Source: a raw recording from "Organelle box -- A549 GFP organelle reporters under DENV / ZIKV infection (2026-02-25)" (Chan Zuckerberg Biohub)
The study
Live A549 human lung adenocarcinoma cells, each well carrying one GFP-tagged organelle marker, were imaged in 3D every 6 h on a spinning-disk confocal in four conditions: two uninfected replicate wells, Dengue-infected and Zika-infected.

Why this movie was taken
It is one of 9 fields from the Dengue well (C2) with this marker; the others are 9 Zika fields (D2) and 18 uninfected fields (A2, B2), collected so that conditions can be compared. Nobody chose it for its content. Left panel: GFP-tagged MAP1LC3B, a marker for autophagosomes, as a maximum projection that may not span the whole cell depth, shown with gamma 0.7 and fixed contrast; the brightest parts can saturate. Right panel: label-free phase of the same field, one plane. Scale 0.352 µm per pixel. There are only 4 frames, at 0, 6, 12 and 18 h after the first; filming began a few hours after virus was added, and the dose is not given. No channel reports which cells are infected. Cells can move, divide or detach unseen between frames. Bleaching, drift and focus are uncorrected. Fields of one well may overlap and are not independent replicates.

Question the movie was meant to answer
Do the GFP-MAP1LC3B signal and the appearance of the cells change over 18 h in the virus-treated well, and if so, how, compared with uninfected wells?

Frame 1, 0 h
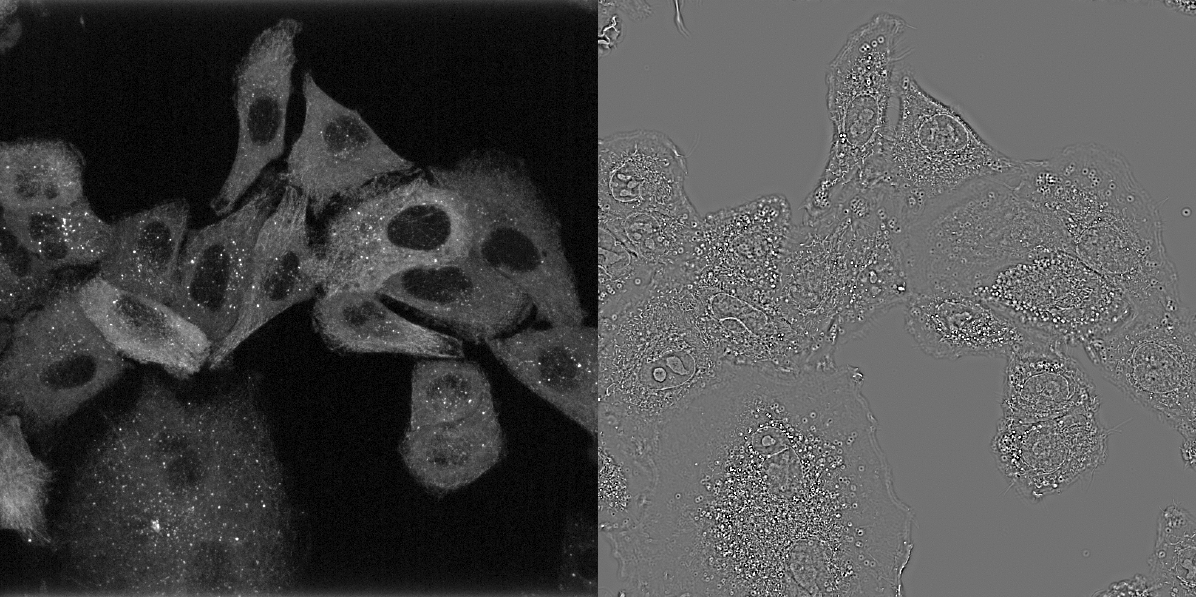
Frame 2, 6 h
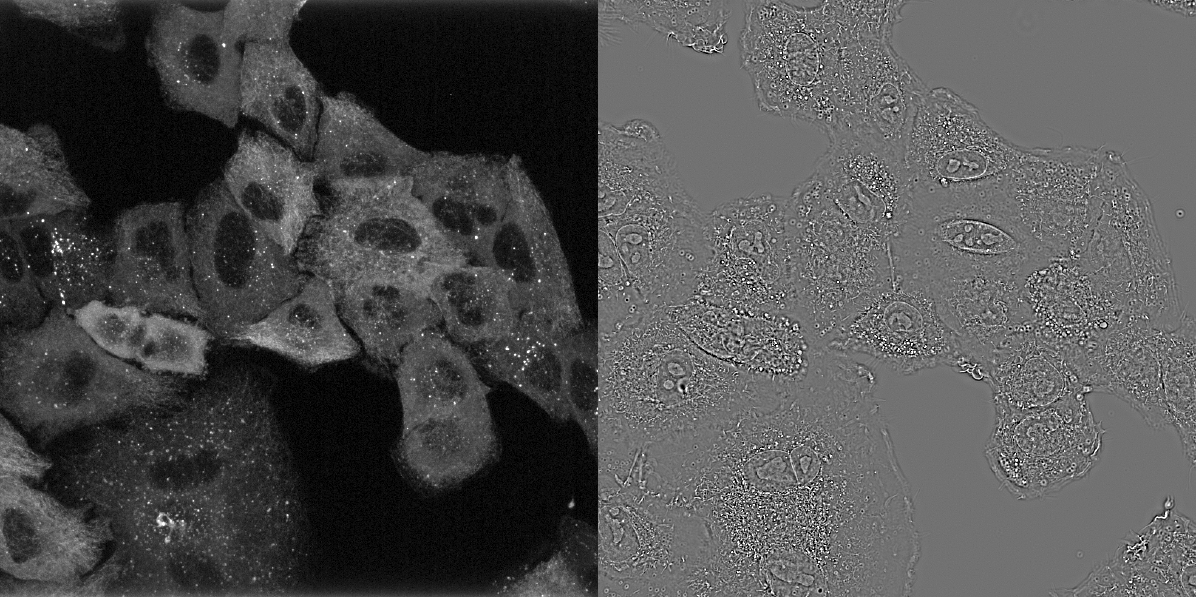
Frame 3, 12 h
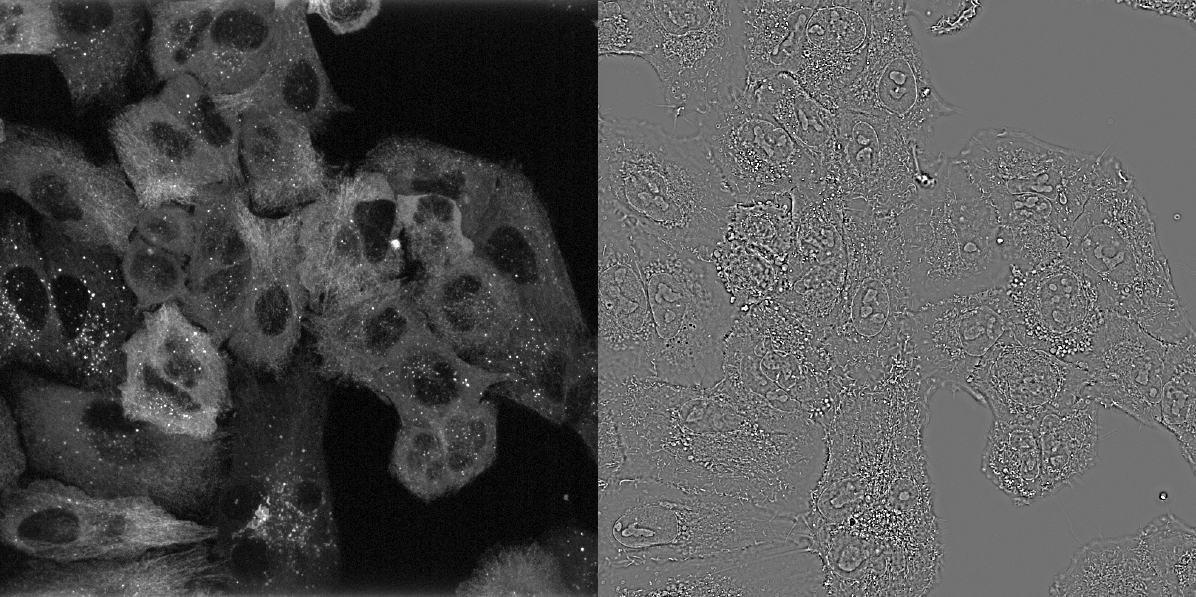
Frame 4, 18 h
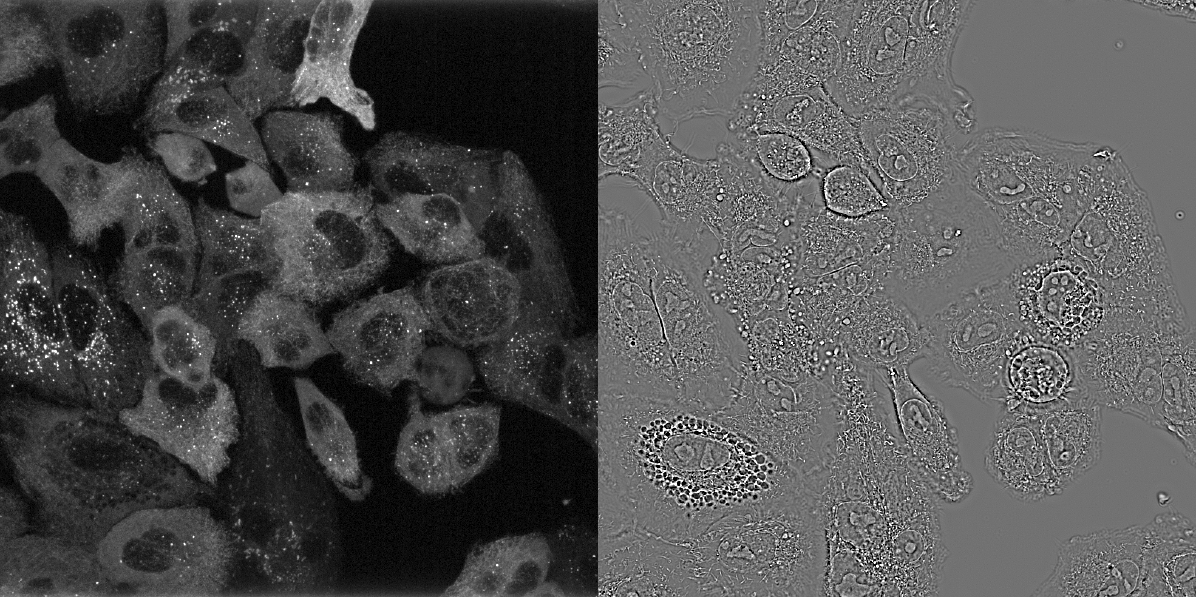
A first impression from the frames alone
One cell fills its perinuclear cytoplasm with a honeycomb of LC3-free vacuoles within a single 6 h interval. Seen: at 12 h the cell occupying this place is flat and ordinary. At 18 h closely packed round vacuoles ring an intact nucleus, while the cell stays spread and attached. Diffuse GFP-LC3B is dimmer inside the vacuoles and does not coat their rims. Established knowledge: cytoplasmic vacuolation can come from dilated ER (paraptosis-like, reported with Zika), swollen macropinosomes or late endosomes (methuosis, PIKfyve loss), or LC3 conjugation to single membranes, which would give LC3 rims. Inference: missing rims argue against LC3-decorated single-membrane vacuoles and favour dilated ER or unlabelled endosomes. The change is fast and complete in one cell while its neighbours are unaffected, which suggests a threshold event, possibly a late stage of infection. Cell identity between 12 and 18 h is likely but unproven.

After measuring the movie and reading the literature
Honeycomb vacuoles fill single cells in dengue well
In the dengue-treated well, two lung cells (one in each of two fields) packed the space around their nucleus with tiny fluid-like bubbles between two pictures taken 6 hours apart, with no visible coat of the autophagy marker; no cell in three uninfected fields looked like this, but nothing shows whether the cells were infected.

What cannot be tested comes first: no channel shows infection, ER or endosomes, so cause and origin are inferences. The automatic counts that might have replaced unblinded scoring found the main cell but did not separate the second cell from controls.

What is seen is clear. At 18 h one spread cell of roughly 30-35 in the Dengue field has its nucleus ringed by a honeycomb of small vacuoles; at 12 h the cell there is ordinary. The 146 dark cores have a median diameter of 1.4 µm, maximum 2.8 µm. A second Dengue field has one such cell at 18 h, with larger polygonal vacuoles, absent at 12 h. That makes 2 cells in 2 of 2 Dengue fields. The one Zika field has irregularly vacuolated cells but no tight honeycomb. Three uninfected fields have none in 12 frames. The neighbours are not all unaffected: two other cells in the main field also changed.

In paired measurements GFP is about 23% lower inside the vacuoles than at the wall (59 vacuoles), and about 19% lower in the second cell (37 vacuoles). The wall does not exceed the surroundings in either, while puncta in the same cell stand out strongly. Ring-like vesicles and granules in controls show no measurable GFP exclusion, with larger errors.

Could the processing have made this? The phase is a single reconstructed plane and can invert contrast out of focus, but the nucleus is in focus and GFP, an independent channel, has holes at the same places. The GFP is a maximum projection, which would dilute a dip and could hide faint or out-of-plane rims; absence of a rim is therefore a limit, not proof. Averaging over vacuoles could also blur a thin rim. The four-frame sampling gives only an upper bound of about 6 h, conditional on cell identity, and does not show a threshold event.

The best explanation is late virus-associated vacuolation of single cells, perhaps dilated ER, as reported for Zika. Swollen endosomes remain a serious rival because missing LC3 does not separate the two. A non-viral cause is not excluded with one Dengue well. Lipid droplets are unlikely.

The nearest Dengue paper I opened reports vacuolation of monocytic cells (PMC8121593). What remains is a modest addition: live, before-and-after views of two A549 cells in a Dengue-treated well, with no measurable LC3 coat. The record reports nothing on this. Viral antigen with ER and late-endosome markers, scored blind over all fields and more wells, would decide it.

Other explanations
(1) Swollen late endosomes or macropinosomes (methuosis- or PIKfyve-type), about 0.25-0.3. For: round, phase-lucent, tightly packed, LC3-negative. Against: nothing decisive in these channels.
(2) Vacuolation unrelated to virus (well effect, phototoxicity, sporadic dying cell), about 0.25. For: only 2 cells, one well; uninfected fields do contain ring-like vesicles (un1_3) and a clump of dark granules (un1_2). Against: those control structures show no measurable GFP exclusion by the same test (un1_3 at 0 h: +0.006 ± 0.009, n = 32; at 6 h: -0.009 ± 0.015, n = 7; un1_2 clump: +0.027 ± 0.018, n = 20). This is weak evidence because the errors are large and those structures smaller.
(3) Lipid droplets, about 0.05. In-focus droplet-like granules in the field are phase-bright while these are dark with the nucleus in focus. GFP exclusion alone would not decide.
(4) Focus or contrast-inversion artefact, below 0.05. Nuclear envelope and nucleoli are sharp, and GFP holes in an independent channel coincide with phase holes.
(5) LC3-decorated single membranes, below 0.1. No rim measured, but a projection can hide faint or out-of-plane rims.
(6) A different cell moved in, about 0.1 for the main movie.

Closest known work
NEAREST OPENED: PMC8121593 (passages read): Dengue induces massive vacuolation of monocytic cells in whole blood, TNF-dependent; ER origin only speculated. Same: Dengue and massive vacuoles. Differs: blood phagocytes, no LC3 imaging. PMC7508361 (passages read): Zika in human myoblasts, paraptosis-like vacuolation by electron microscopy at 48 h. Differs: virus, cell type, fixed samples.
PMC6971992 (review, passages read): Zika ER-derived vacuoles, blocked by PI3K/Akt inhibition, not by a caspase inhibitor.
PMC9555206 (passages read): Zika-induced vacuoles in neural progenitors.
PMC11496782 (results read): label-free imaging of Japanese encephalitis virus in Vero cells; dark perinuclear ovals are convoluted membranes, not a honeycomb.
PMC5470047, Monel et al. 2017: not in the open collection, not read; known from papers citing it: massive vacuolation and paraptosis-like death with Zika in HeLa, fibroblasts and astrocytes.
PMC1082913 (abstract only): Dengue-2 uptake in monocytes gives huge vacuoles at 1-6 h.
LEFT AS NEW: a live before-and-after view in A549 cells of a Dengue-treated well, with an LC3 reporter showing no measurable coat.

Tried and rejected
Measurements against the reading, all reported:
(a) Counting all dark blobs did not separate conditions: un1_2 reached 42 within 30 px, main movie 43.
(b) Counting larger round dark regions found the main cell (15 within 14 µm) but gave DENV_4 6, equal to the un1_2 clump at 6; ZIKV_6 4, un1_3 4.
(c) A detector for wall-enclosed compartments, run after review, found the main cell only modestly at one threshold (14 in the field, 5 within 14 µm; DENV_4 3 and 1; controls at most 2 and 1) and failed at the other (main 3, DENV_4 0, controls up to 2), so it missed the visible DENV_4 case and is uninformative there.
Thus the condition difference beyond the main cell rests on unblinded inspection.
(d) A first DENV_4 GFP profile had large errors (0.098 against 0.118, n = 20); the paired test with 37 vacuoles is clearer.
(e) The 186-hit blob count in the main cell included nuclear and off-cell false hits and is not used as a vacuole count.
(f) The first puncta control included part of a brighter neighbour and was replaced.
(g) The core dip depends on the core radius: about 30% at the centre pixel, 23% over 1.5 px.

